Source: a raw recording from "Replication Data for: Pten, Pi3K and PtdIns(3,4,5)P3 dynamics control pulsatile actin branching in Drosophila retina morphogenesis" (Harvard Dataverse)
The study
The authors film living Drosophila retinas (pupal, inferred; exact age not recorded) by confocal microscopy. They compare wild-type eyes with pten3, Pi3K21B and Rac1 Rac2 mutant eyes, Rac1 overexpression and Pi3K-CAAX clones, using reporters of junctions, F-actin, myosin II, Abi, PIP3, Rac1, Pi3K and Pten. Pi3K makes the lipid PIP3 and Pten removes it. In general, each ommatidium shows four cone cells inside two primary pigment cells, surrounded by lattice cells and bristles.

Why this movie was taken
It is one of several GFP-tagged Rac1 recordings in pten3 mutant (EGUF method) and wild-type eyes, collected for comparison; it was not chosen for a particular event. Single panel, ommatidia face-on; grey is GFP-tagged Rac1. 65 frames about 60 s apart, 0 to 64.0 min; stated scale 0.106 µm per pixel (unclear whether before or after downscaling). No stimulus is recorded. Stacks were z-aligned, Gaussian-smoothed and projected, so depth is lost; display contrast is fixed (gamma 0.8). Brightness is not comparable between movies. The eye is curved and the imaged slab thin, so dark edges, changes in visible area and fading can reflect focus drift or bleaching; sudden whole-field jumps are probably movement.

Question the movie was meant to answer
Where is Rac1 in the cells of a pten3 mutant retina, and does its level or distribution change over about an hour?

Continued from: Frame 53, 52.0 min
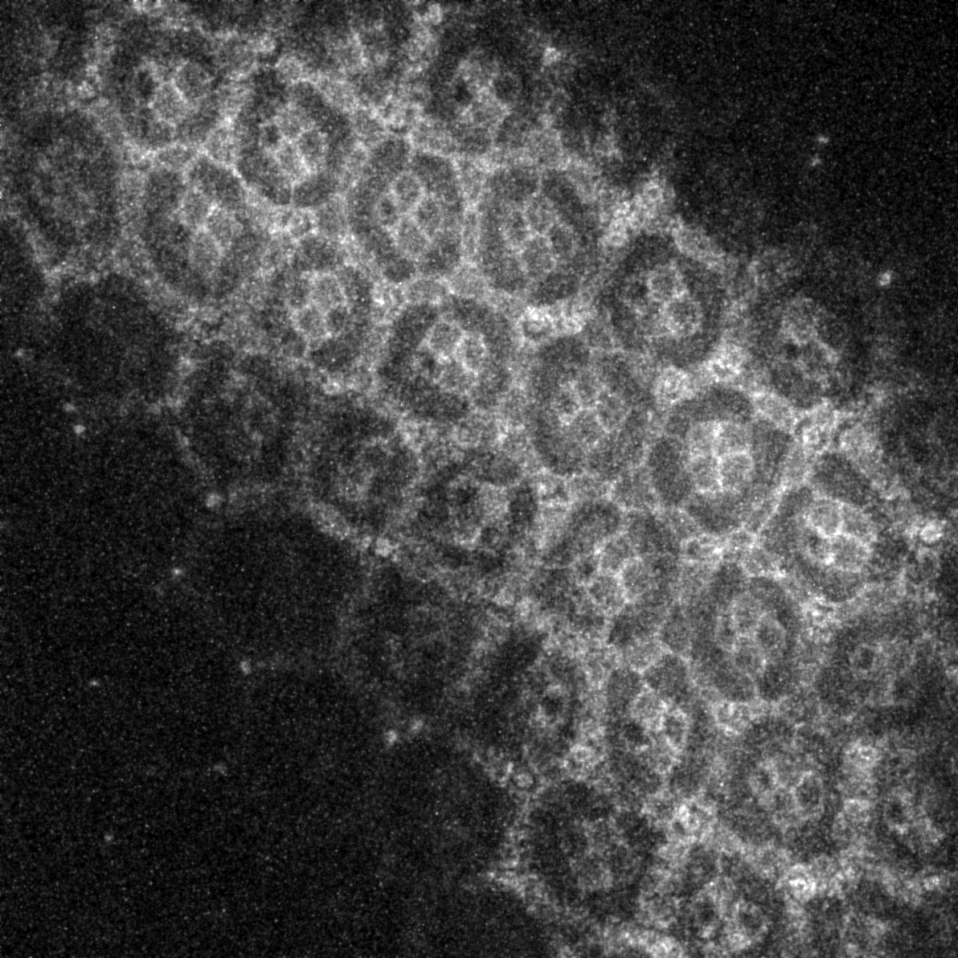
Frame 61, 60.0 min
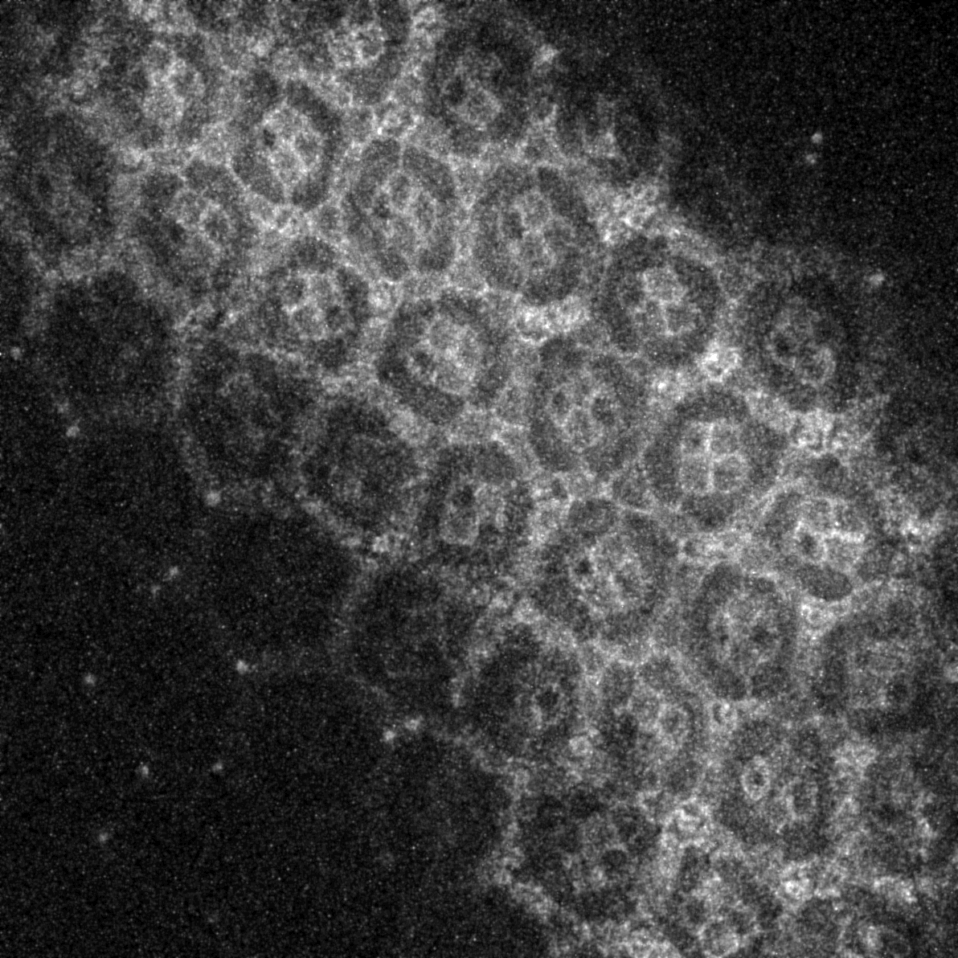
Rac1 remains richest in cone and lattice cells and poorest in primary pigment cells, but the tissue dims again: central cone cells lose about 10% of their signal, pigment and lattice cells 6–7%. Because all cell types fade together, bleaching or depth is a likelier cause than Rac1 leaving any one of them. Upper-left cone outlines soften again, consistent with continuing uneven depth shifts.

The right-hand cone group keeps its Rac1-rich cross throughout. Its immediate neighbour also keeps one contact layout, four cells joined by a short central contact, although single frames emphasise different parts of it: a clearer cross at 55–56 min and a strong line along one contact at 60 min. That line could be a brief local rise in Rac1, but nothing suggests that the cells have changed neighbours.

The Rac1-poor compartments remain where they were. The cone group below that neighbour again shows a pair, one in each of two opposed cone cells, standing out better from about 57 min. They may be vacuoles, other organelles or nuclei that exclude Rac1, or places where the slab cuts these two cells at a different depth.

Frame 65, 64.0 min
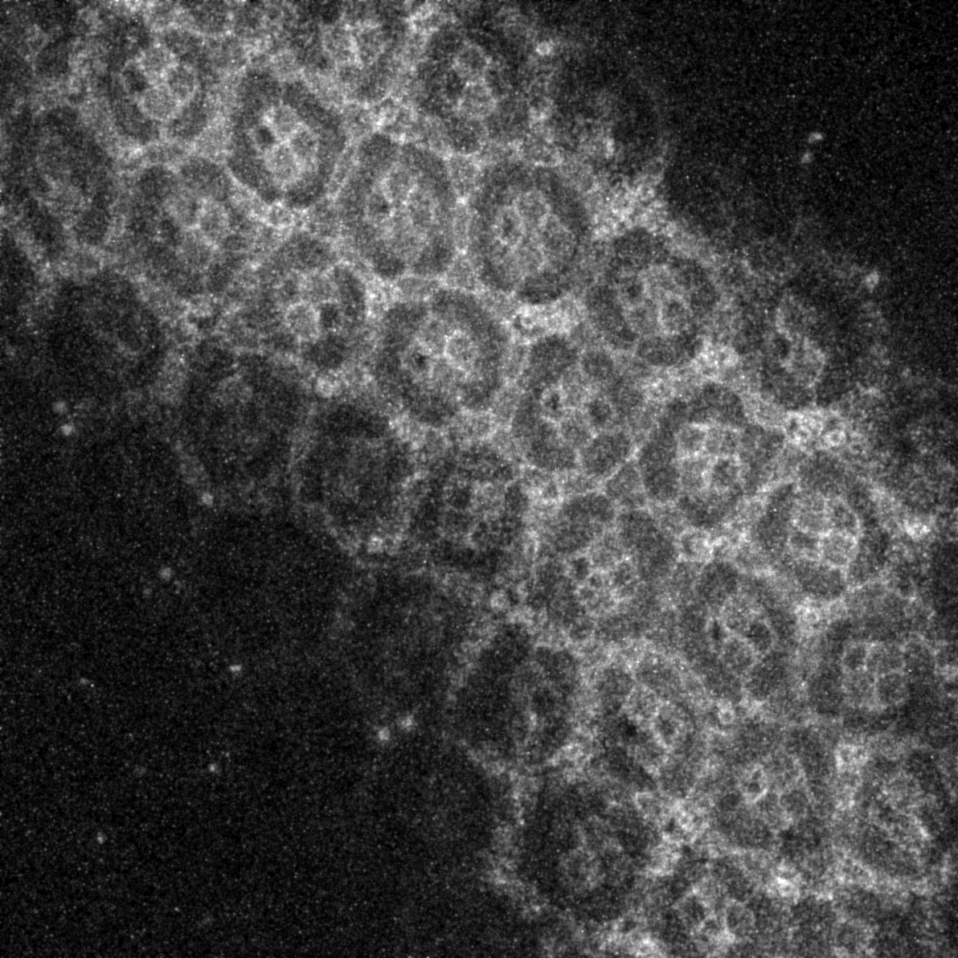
Rac1 ends the hour with the ranking it began with, richest in cone and lattice cells and poorest in primary pigment cells, but at a lower signal. In the central ommatidia cone and lattice cells have lost about a third and primary pigment cells about a quarter since the start. Part of this went in the single step at 12 min and the rest gradually, so bleaching and depth are the likely causes; a real decline in total Rac1 cannot be excluded, and active Rac1 could vary unseen.

Over these last four minutes the cone contacts do not change. The right-hand cross is still present at 64 min, though rough, with dark spots in two opposed cells, and its neighbour keeps the same four-cell outline while the strong line along one contact fades. In a lower group, the Rac1 ring around one cone cell looks longer at 61 min and rounder again at 62 min, too brief a change to separate from noise.

In the cone group below that neighbour, the two Rac1-poor compartments are distinct at 63–64 min, still in the same opposed pair of cone cells in which they have sat for the whole hour.

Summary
The pupal eye packs cone cells, primary pigment cells, lattice cells and bristle groups into repeating ommatidia. In other work, active Rac1 promotes branched actin that expands junctions against myosin II. Here, total Rac1 is rich in cone and lattice cells and poor in primary pigment cells from 0 to 64 min, and ommatidia keep their arrangement. Rac1 follows the contacts of each cone quartet, and that contact pattern stays the same all hour; the crosses, Y-shapes and loops of single frames are mostly one layout seen through noise. In lattice cells it alternates between grainy signal and thin borders: sharper by 8–11 min, grainy at 12, sharper by 20, softer by 36 and sharp again at 52 min. The signal is not constant. It rises slightly to 11 min, drops within one minute at 12 min (about a fifth in the central cone cells, around half at the margins), partly recovers, then fades. By the end central cone and lattice cells have lost about a third and pigment cells about a quarter, while lower-left ommatidia have lost most of their signal and some upper-left ones hardly any. Slab movement and bleaching explain this better than Rac1 recruitment or loss.

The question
The movie answers location well and change only partly. Rac1 lies along cone contacts and in lattice and bristle cells, with membrane-associated and diffuse or vesicular pools both likely. Primary pigment cells contain less, but thin lines mark some of their borders. The frames at 0, 28, 52 and 64 min show this ranking persisting. The level falls, but in all cell types together, and two wild-type recordings from the same dataset fade by about a third or more over a similar time, one with its own abrupt drop. The fall therefore cannot be read as an effect of losing pten3. No tissue-wide pulse is evident. GFP reports total Rac1, not activity.

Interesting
First, primary pigment cells stay Rac1-poor beside Rac1-rich neighbours. The wild-type recordings show the same dark rings, so this does not depend on losing Pten. The cells may hold less Rac1 or spread it differently with depth. I am confident of the contrast, not its cause. Full z-stacks with a membrane marker, and Rac1 antibody staining, would separate these; an activity sensor would show whether low total means low active Rac1.

Second, Rac1-poor compartments, about 1.5–2 µm across at the stated scale, sit in one opposed pair of cone cells in most quartets and stay there for the hour. The pair is the one held apart by the central contact, so by known geometry the anterior and posterior cells [PMC8180261]. I am confident of the pairing and persistence, less so of the identity: vacuoles, nuclei or a different cutting depth are all possible. They look shallower in one wild-type recording and intermediate in a second pten3 one, too few eyes to call a mutant effect. Deeper stacks with nuclear, endosome, lysosome and membrane markers would test it.

Third, the cone quartets are steady while the signal around them shifts. Each keeps the same four-cell contacts and Rac1 along them, including the right-hand cross still present at 64 min. Cone cells exchange neighbours over about 10 h in other work [PMC8180261], so an hour without rearrangement is expected, and the central contact suggests their exchange is already complete. Rac1 could still turn over quickly within this fixed pattern; FRAP with a junction marker would show it. One narrow lattice contact was strongly Rac1-rich to about 14 min and had lost its sharp line by 20 min, the best candidate here for a local change, though depth could cause it.

